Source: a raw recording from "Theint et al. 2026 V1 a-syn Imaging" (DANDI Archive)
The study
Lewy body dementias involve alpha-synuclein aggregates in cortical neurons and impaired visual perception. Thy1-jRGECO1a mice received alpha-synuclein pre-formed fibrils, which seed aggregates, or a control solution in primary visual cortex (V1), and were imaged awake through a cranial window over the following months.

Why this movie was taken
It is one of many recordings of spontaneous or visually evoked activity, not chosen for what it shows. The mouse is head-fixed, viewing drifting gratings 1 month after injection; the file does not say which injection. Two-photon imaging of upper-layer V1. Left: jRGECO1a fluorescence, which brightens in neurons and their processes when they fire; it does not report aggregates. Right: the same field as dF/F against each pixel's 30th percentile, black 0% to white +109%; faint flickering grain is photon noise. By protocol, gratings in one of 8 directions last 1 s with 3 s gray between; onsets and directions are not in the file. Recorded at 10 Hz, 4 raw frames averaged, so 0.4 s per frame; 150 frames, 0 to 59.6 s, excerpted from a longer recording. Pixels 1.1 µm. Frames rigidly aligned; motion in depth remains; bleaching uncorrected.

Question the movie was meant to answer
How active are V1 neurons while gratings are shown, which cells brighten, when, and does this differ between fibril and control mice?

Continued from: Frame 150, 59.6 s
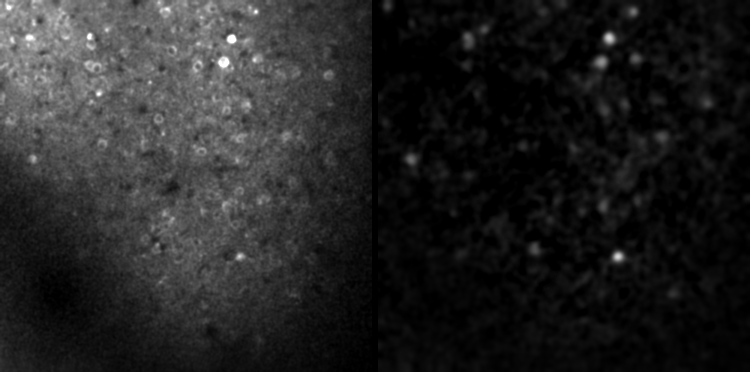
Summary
Thy1-driven pyramidal cells in upper-layer V1 admit calcium when they spike, so jRGECO1a reports bursts as somatic brightening and shared activity as neuropil brightening. Over 59.6 s, firing was mostly sparse and passed between small, changing groups. The main exception was an active episode from 2.4 to 8.0 s, when neuropil stood as much as 27% above its typical level and about three times as many spots were active as at other times; its pattern partly returned from 41.2 to 44.0 s. The central neuron fired strongly from 3.2 to 4.4 and 6.4 to 8.4 s, then only weakly, so its firing belonged mainly to that episode. Running or arousal could explain it: in other mice, locomotion raises calcium transients in V1 excitatory cells during gratings (PMC5030095). One low-field neuron instead responded every 4.0 s throughout, and neuropil on the far side usually rose with it. Neuropil lulls up to 18% below its typical level, at 8.8 to 10.0, 12.8, 20.8, 24.8, 34.0, 36.4, 44.4 to 46.0, 52.4, 56.4 and around 58.4 s, mostly began about 1 s after that response. The same capillaries and resting rings stayed in view, so depth movement explains little of the turnover.

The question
Partly. V1 firing is sparse: usually about a dozen spots stand out, with the strongest changing every frame or two, and about 40 during the active episode. At least one neuron is very probably grating-driven: it responded in all fifteen cycles, from 3.6 to 59.6 s. Another grating recording of this mouse shows a 4 s recurrence in its image pattern and one in another mouse shows it weakly; it is scarcely detectable in a third mouse, and two black-screen recordings lack it. A few other somata follow the cycle less regularly. Because directions are missing, tuning cannot be measured, and for most cells visual and spontaneous firing cannot be separated. The fibril-versus-control comparison is not answered at all: this is one mouse with unknown treatment, and jRGECO1a does not report aggregates.

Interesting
1. The low-field neuron rose and fell like a calcium transient on every 4.0 s cycle, although successive gratings should differ in direction. It may be broadly tuned or respond to any grating onset. Confidence in grating drive is high, in the tuning low. Stimulus logs with responses averaged by direction would settle it.

2. Nine of eleven neuropil lulls, counting one at 0.4 s, began 0.8 to 1.2 s after that neuron's peak in the cycle. Resting rings lost only about 4% of their contrast while tissue dimmed about 12%, so a pause in background firing, perhaps inhibition after the response, fits better than dimmer light or lost focus. Other work also finds strong, coherent neuropil responses to gratings in mouse V1 (PMC5519560). Confidence in the timing is fairly high, in the cause moderate. Stimulus timing, running, pupil and a calcium-insensitive fluorophore should be recorded together.

3. Neighbouring upper-cluster somata brightened together at 59.6 s, but the upper one had fired alone at 27.6 s. Shared input or a local ensemble is possible; confidence is low. Repeated gratings, with pairwise correlations after removing neuropil signal, would test this.

